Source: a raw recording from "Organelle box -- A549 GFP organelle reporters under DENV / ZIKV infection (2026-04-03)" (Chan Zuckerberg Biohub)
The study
Live A549 human lung adenocarcinoma cells, each well carrying one GFP-tagged organelle marker, were imaged every 6 hours on a spinning-disk confocal in two uninfected wells, a dengue-infected well and a Zika-infected well. With this marker, 14 uninfected, 9 dengue and 9 Zika fields were filmed.

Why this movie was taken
It is one uninfected control field (well B5) in a collection following organelles with and without virus. It was not chosen for what it shows and may be uneventful. Left: GFP-tagged GOLGA2, a Golgi apparatus marker, as a maximum projection that may not span the cells' whole depth; gamma 0.7, brightest parts can saturate. Right: the same field in label-free phase, one plane, reconstructed from brightfield. Nucleus and membrane predictions are not shown. Four frames, at 0, 6, 12 and 18 h after the first; filming began a few hours after virus was added to the infected wells. 0.352 µm per pixel. Cells can move, divide or detach unseen between frames. Bleaching, drift and focus are uncorrected; fields of one well may overlap.
Question the movie can help with: how do the Golgi marker's arrangement and brightness, and the cells' shape and number, compare across 18 h without virus?

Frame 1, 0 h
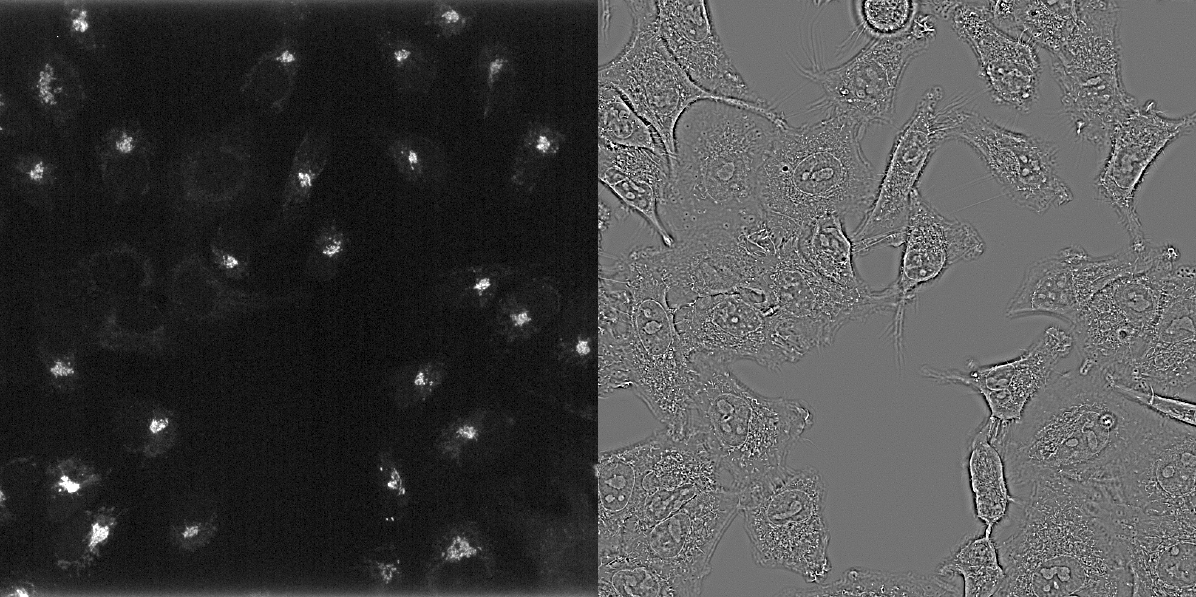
In these A549 lung epithelial cells, GFP marks GOLGA2 (GM130), a matrix protein on the cis face of the Golgi, where cargo arrives from the ER. From other work, GOLGA2 helps tether incoming vesicles and link stacks into a ribbon (PMC8581157), which dynein holds near the centrosome on microtubules. The ribbon breaks down reversibly in mitosis. Dengue and Zika particles assemble at the ER and mature through the Golgi, so this uninfected field shows how much Golgi shape, brightness and cell number vary without virus.

At this first time point most labelled cells hold one compact, juxtanuclear Golgi, grainy or lobed in the close-up, as expected of an interphase ribbon seen in projection. Marker level differs between cells: the two brightest Golgi, at the lower left, are saturated, while a few spread cells in the left half show only a faint ring of haze around a dark nucleus, probably from low expression or autofluorescence. A broader, brighter haze without a compact Golgi lies at the lower right corner. One narrow cell has Golgi puncta strung beyond its main cluster.

The cells are subconfluent, some flattened in patches and others spindle-shaped with thin processes, leaving roughly a fifth of the field as open substrate to move and divide into. One round cell is cut off by the upper edge, where background glare hides any dim marker. It could be mitotic or detaching, and a single frame cannot decide.

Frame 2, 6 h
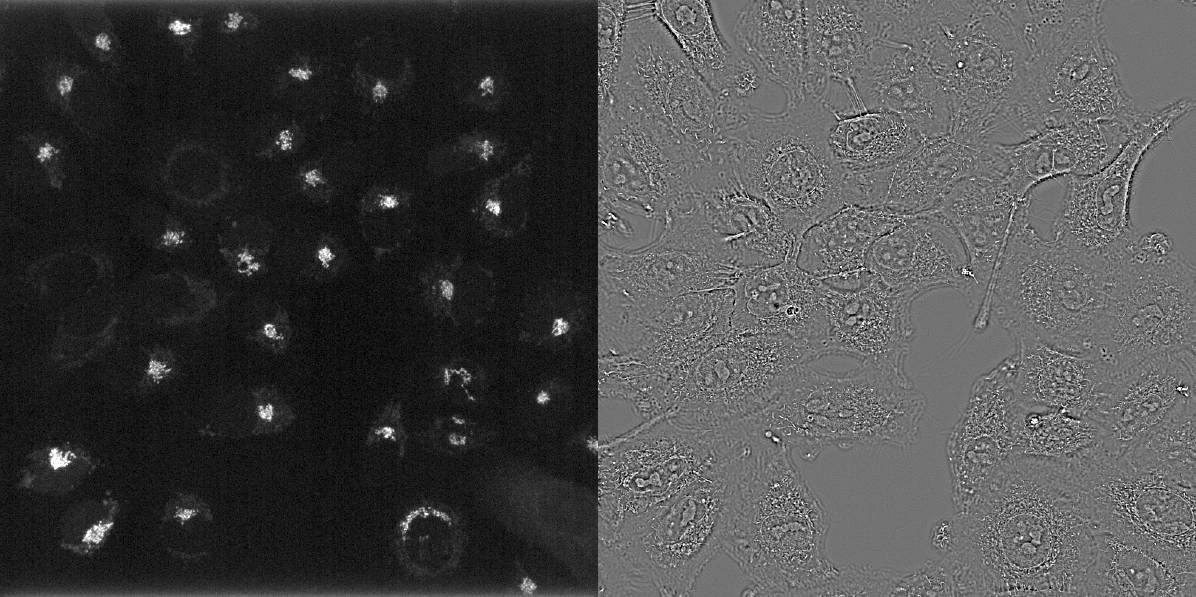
The uninfected cells have spread and closed ranks, and bare ground has fallen from about a fifth of the field to a tenth. Flattened neighbours now meet across much of the formerly open substrate, and fewer cells are spindle-shaped, although one still trails a long, thin process beside the remaining gap. About 30 Golgi are visible against slightly fewer at 0 h. That fits migration, division or both, but six-hour gaps prevent confident tracking. The rounded cell at the upper edge is no longer there. Flat cells with compact Golgi now occupy bare ground beside its place and could be daughters or arrivals, so its fate is unresolved.

Most cells keep a compact juxtanuclear Golgi of similar brightness, so the ribbon was largely maintained or re-formed as they moved. Three cells differ most: one large flat cell has GOLGA2 arranged in an arc around its nucleus, another has a thin, unwound, branching ribbon, and a denser cell nearby has two separate clusters. Cell-cycle stage could explain the arc, since in RPE1 cells the compact G1 Golgi stretches along the nuclear envelope through S phase and G2 (PMC7290758). Altered centrosome position or stress are alternatives; no virus was added to this well. The faint left-hand cells still show only perinuclear haze, supporting a lasting difference between cells. The lower-right haze is wider, brighter and more even, so it may have a different source.

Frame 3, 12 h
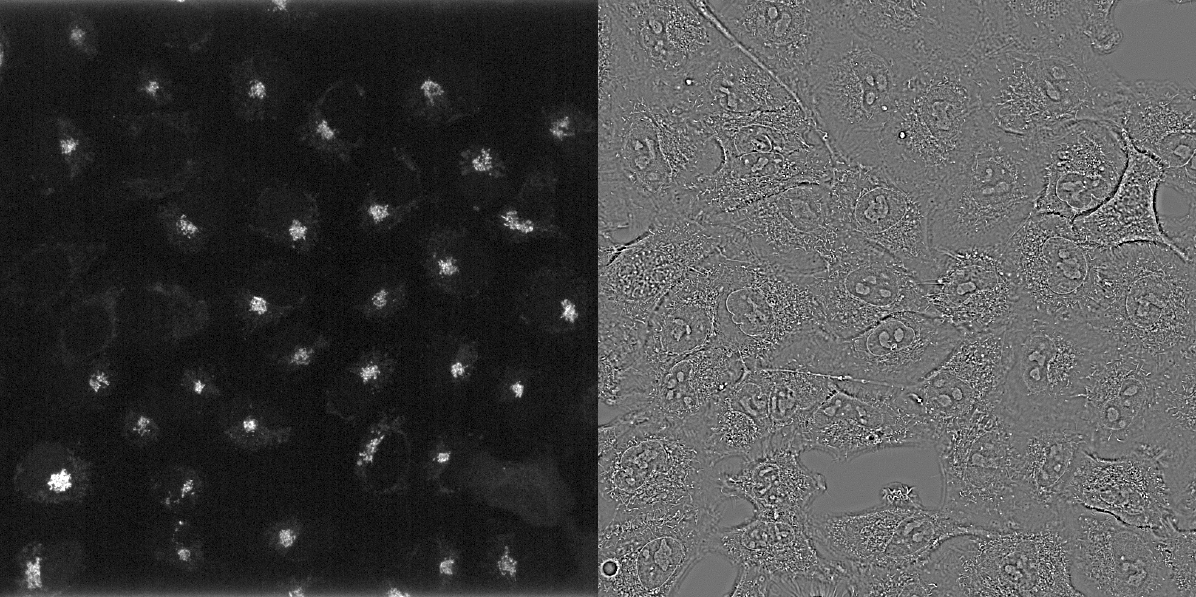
The uninfected monolayer keeps filling in. Cells now cover most of the open substrate, leaving a small gap low in the field and a few at the edges, and about 35 Golgi are visible against about 30 at 6 h. Several smaller GOLGA2 clusters now lie close together in the lower left, as recent division would produce, but no mitosis was caught and migration could do the same. A stellate cell and a long process crossing its neighbours show that some cells remain elongated.

The branching ribbon, split clusters and broad arc seen at 6 h are absent from their earlier places, where Golgi are now mostly compact. Those forms were probably transient, although the cells cannot be matched securely; one elongated Golgi beside a nucleus could be the former arc. Another cell has puncta strung away from its cluster. Brightness still differs between cells without an obvious overall shift, and the haze-only cells persist, as expected of stable differences in expression.

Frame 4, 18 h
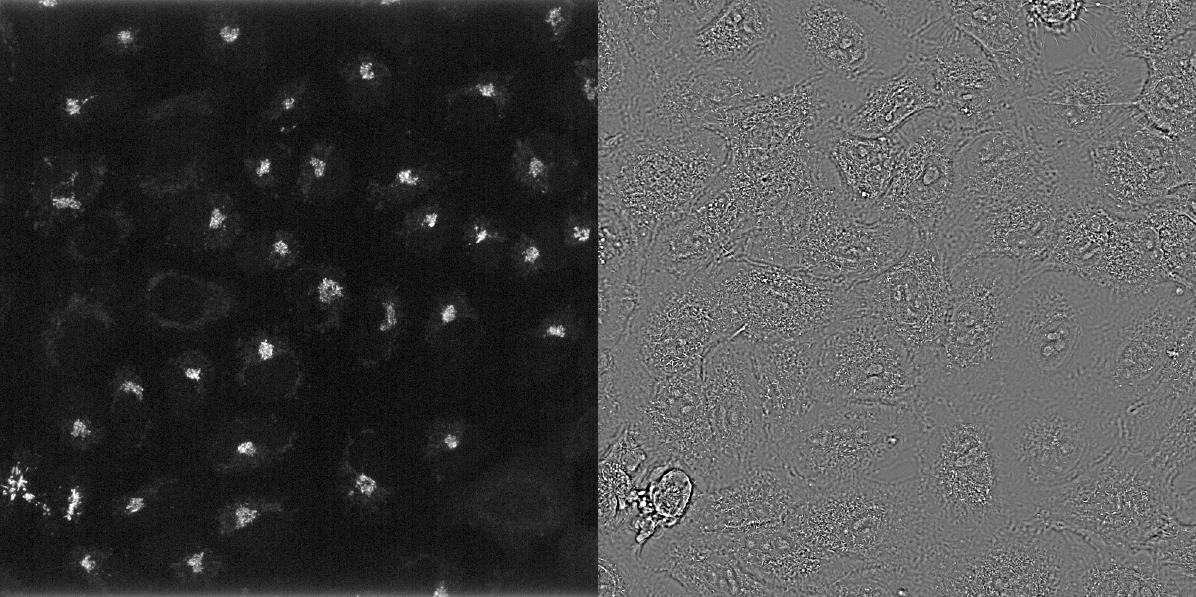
The uninfected monolayer has nearly closed: flattened cells have taken most of the low gap, and only small openings remain, one beside a rounded cell at the upper edge. The stellate cell and the long process seen at 12 h are no longer recognisable, though one thin straight process still crosses a neighbour near that opening. About 35 to 40 Golgi are visible, at most a modest rise since 12 h, so spreading and migration probably did much of the filling. Most GOLGA2 remains compact and juxtanuclear at similar brightness, with occasional stretched ribbons and one flat bar with scattered puncta.

The exception is at the lower left, where neighbouring cells have retracted. A ragged, granular cell at the edge holds GOLGA2 in bright, coarse fragments, and a few puncta trail into blebbed material between it and a rounded cell. The rounded cell keeps its GOLGA2 in one bright elongated cluster. These are the two strongest marker signals in the field, close to where the brightest Golgi lay at 12 h, so that cell is probably one of them. The blebs and ragged outline favour death or detachment, and Golgi disassembly under stress is known from other work (PMC4635215). Mitosis or recent division is less likely but not excluded: round cells in other uninfected fields here have smooth outlines, retraction fibres and scattered GOLGA2 puncta. The rounded cell at the upper edge has similar fibres and may be mitotic, but it is cut off in edge glare, so its Golgi cannot be judged. Fragmentation also arises without virus, so it alone would not indicate infection. Haze-only cells persist.

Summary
GOLGA2 sits on the cis-Golgi; from other work, it helps tether incoming vesicles and link stacks into a ribbon (PMC8581157), which dynein gathers near the centrosome. At 0 h these uninfected A549 cells were subconfluent, some spindle-shaped, and most labelled cells held one compact juxtanuclear Golgi. By 6 h the cells had flattened and met across much of the open substrate, while a few Golgi were arced, branched or split. At 12 h those forms were no longer in their earlier places and the gaps had shrunk further. By 18 h the monolayer was nearly closed. Most cells therefore kept or rebuilt a compact Golgi as the population changed shape and spread. The clear exception, at 18 h, was a retracted lower-left group: a ragged cell with GOLGA2 in bright fragments beside blebbed material and a rounded cell whose GOLGA2 stayed in one elongated cluster. They were probably dying or detaching. Migration, spreading and division could all have filled the gaps, but no division was caught with certainty and six-hour intervals prevent secure tracking.

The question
Partly answered. All four frames show mostly compact, juxtanuclear GOLGA2, with stretched or divided forms in a minority, clearest at 6 h, and fragments in one ragged cell at 18 h. Brightness differs strongly between cells; the median Golgi signal falls only about a tenth over 18 h, too little to interpret given saturation and uncorrected bleaching or focus. Cells go from partly spindle-shaped to flattened, and bare ground falls from about 22% of the field to 10%, 3% and almost none. Visible Golgi rise from just under 30 to about 30, 35, then 35 to 40, but haze-only cells and movement across the edges make this an imperfect cell count. Three other uninfected fields also filled in and gained Golgi, so the trend is not peculiar to this field. These few fields cannot represent all uninfected cells, nor show any virus effect.

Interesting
1. The strongest marker signals lie at the lower left in every frame, and at 18 h they belong to the fragmented cell and its rounded neighbour. High marker expression might stress cells, or this may be chance. Low confidence, since the cells were not tracked; follow many cells with a death dye and compare survival across expression levels.

2. Haze-only cells recur in the left half in every frame, with perinuclear signal sparing the nucleus. A separate haze at the lower right is broader, brighter than those rings up to 12 h, and at 12 h fills a cell outline with little sparing of the nucleus. They may have silenced or lost the tag, or the haze may be autofluorescence or marker outside the Golgi, perhaps differing between the two kinds. Their recurrence is fairly sure, the cause is not; stain endogenous GOLGA2 and GFP, and image untagged cells.

3. The arc, branched ribbon and split clusters at 6 h were not found in place at 12 h, suggesting that ribbons reshape within hours. In RPE1 cells the Golgi is compact in G1 and extends around the nucleus by G2 (PMC7290758), so the arc may mark a cell nearing division. Moderate to low confidence, since cells may have moved; image every few minutes with centrosome and cell-cycle reporters.

